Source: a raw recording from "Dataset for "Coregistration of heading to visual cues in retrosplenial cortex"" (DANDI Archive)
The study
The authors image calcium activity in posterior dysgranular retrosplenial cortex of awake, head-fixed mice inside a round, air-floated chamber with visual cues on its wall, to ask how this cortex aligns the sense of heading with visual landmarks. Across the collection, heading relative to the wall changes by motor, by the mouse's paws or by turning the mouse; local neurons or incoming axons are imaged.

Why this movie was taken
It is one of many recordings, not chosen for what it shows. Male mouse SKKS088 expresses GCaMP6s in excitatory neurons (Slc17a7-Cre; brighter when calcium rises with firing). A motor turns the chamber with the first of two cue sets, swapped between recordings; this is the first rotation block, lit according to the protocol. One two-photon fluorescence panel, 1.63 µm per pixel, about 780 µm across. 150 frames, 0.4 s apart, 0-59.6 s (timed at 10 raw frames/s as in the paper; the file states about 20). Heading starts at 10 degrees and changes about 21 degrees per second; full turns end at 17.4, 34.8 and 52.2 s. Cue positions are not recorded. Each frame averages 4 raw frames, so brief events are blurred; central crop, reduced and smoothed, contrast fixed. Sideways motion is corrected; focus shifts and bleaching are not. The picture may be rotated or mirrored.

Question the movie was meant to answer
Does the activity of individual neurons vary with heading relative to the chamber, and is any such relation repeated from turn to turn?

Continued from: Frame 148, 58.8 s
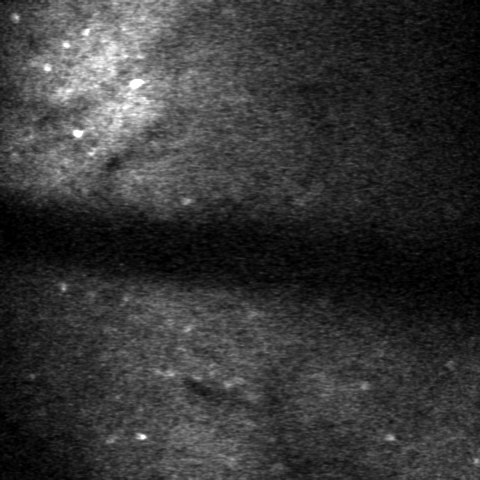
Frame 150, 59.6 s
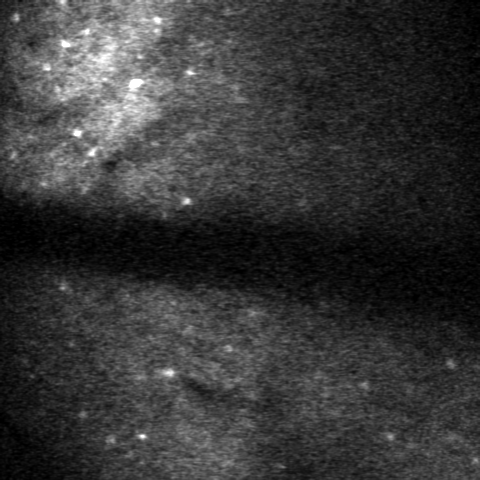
The excitatory neurons end the movie with an abrupt, near-synchronous recruitment on both sides of the vessel shadow, as heading moves from about 147 to 163 degrees. Within about a second of 58.4 s roughly a dozen cells have risen, most of them in the brighter tissue, including the vessel-edge cell and cells that were bright together during the first turn. The neuron that became intense near 91–97 degrees dims only slightly, fitting continued spiking, while a neighbour about 40 µm away brightens. The cell that faded from 58.0 s stays weak.

Across the shadow, the gap-side member of the first-turn pair strengthens stepwise as its partner stays weak. The tissue between the cells changes its pattern unusually fast at 59.2–59.6 s and moves partly back toward its first-turn appearance, so a shift in focal depth probably reveals some of these cells. The diffuse glow rises too, so shared drive from arousal or movement may add to it. The fourth turn stops here, leaving no reliable heading response; more turns with focus held steady would be needed to separate broad tuning from arousal or movement.

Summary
Excitatory retrosplenial neurons report spiking through calcium-bound GCaMP6s, which brightens quickly and fades over a second or more. As the cues circled the fixed head, a sparse active set kept changing on both sides of the vessel shadow. A near-synchronous wave at 2.4–3.6 s, with brighter neuropil, recruited many cells, and activity then passed between cells in staggered bouts. Some bouts were brief, as at 8.8–10 s. Others lasted about 8–10 s: one cell stayed bright until about 15.2 s, and a gap-side neuron from about 17.2 to 27.6 s. One neuron of the gap pair stayed lit for 22 s, and another cell from about 25.6 s to the end. Three cells strengthened nearly together at 32.0–32.4 s, weak, wide recruitment came at 54–56 s, and a second abrupt wave at 58.4–59.6 s. Opposite changes in close neighbours show that much of this turnover was probably firing, although slow focus drift added or hid some cells. The population mixes individual drive with shared input, arousal or movement.

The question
Partly: firing clearly changes while heading changes, but no reliable heading relation repeats. Bouts near 18–105 degrees in the brighter tissue (18.4–22.0, 35.2–40.0 and 52.4–58.0 s) came from three neurons 150–180 µm apart, so they are not one tuned cell. The best true matches are two brighter-tissue cells that lit at about 315–350 degrees on the first and second turns (14.8 and 32.4–33.2 s), but both were silent on the third. Across the 120 clearest cells, traces from the three full turns agree no better than chance (mean correlation −0.01), and two cells agree on every pair of turns, where one is expected by chance. The same comparison does find a neuron in another recording of this mouse with these cues that peaked at 80–85 degrees on three successive turns, and fired once elsewhere. Here, 28 of the 100 clearest cells were active near 110 degrees at 4.8 s but under ten at 22.4 s. Three full turns, focus drift and unmeasured behaviour cannot exclude tuning, especially weak or broad tuning.

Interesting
1. A brighter-tissue group that includes the vessel-edge cell tends to light together, at 2.4–16 s, 38–42 s and 58.4–59.6 s, over many headings. At the end the tissue pattern also shifts partly back toward the first turn. The group may be a movement-linked ensemble or cells sharing a focal depth. I am fairly sure of the recurrence but unsure of its cause. Volumetric imaging or a calcium-insensitive red marker, with face and body tracking, would separate these.

2. One neuron across the shadow was dark until about 24 s, then stayed bright for 34 s, nearly two full turns, far longer than GCaMP6s decay alone would explain. This could reflect persistent firing, slow arousal or a cell with high resting fluorescence drifting into focus. A preferred heading cannot explain it. A red marker would test the focus account.

3. Two neurons about 20 µm apart beside the gap are bright together at 11.6–14.4 s, but then only one stays on until 33.6 s and only the other lights at 59.6 s. Across the movie their signals are weakly opposed, so any shared input is minor. Paired recordings would test whether they are connected.

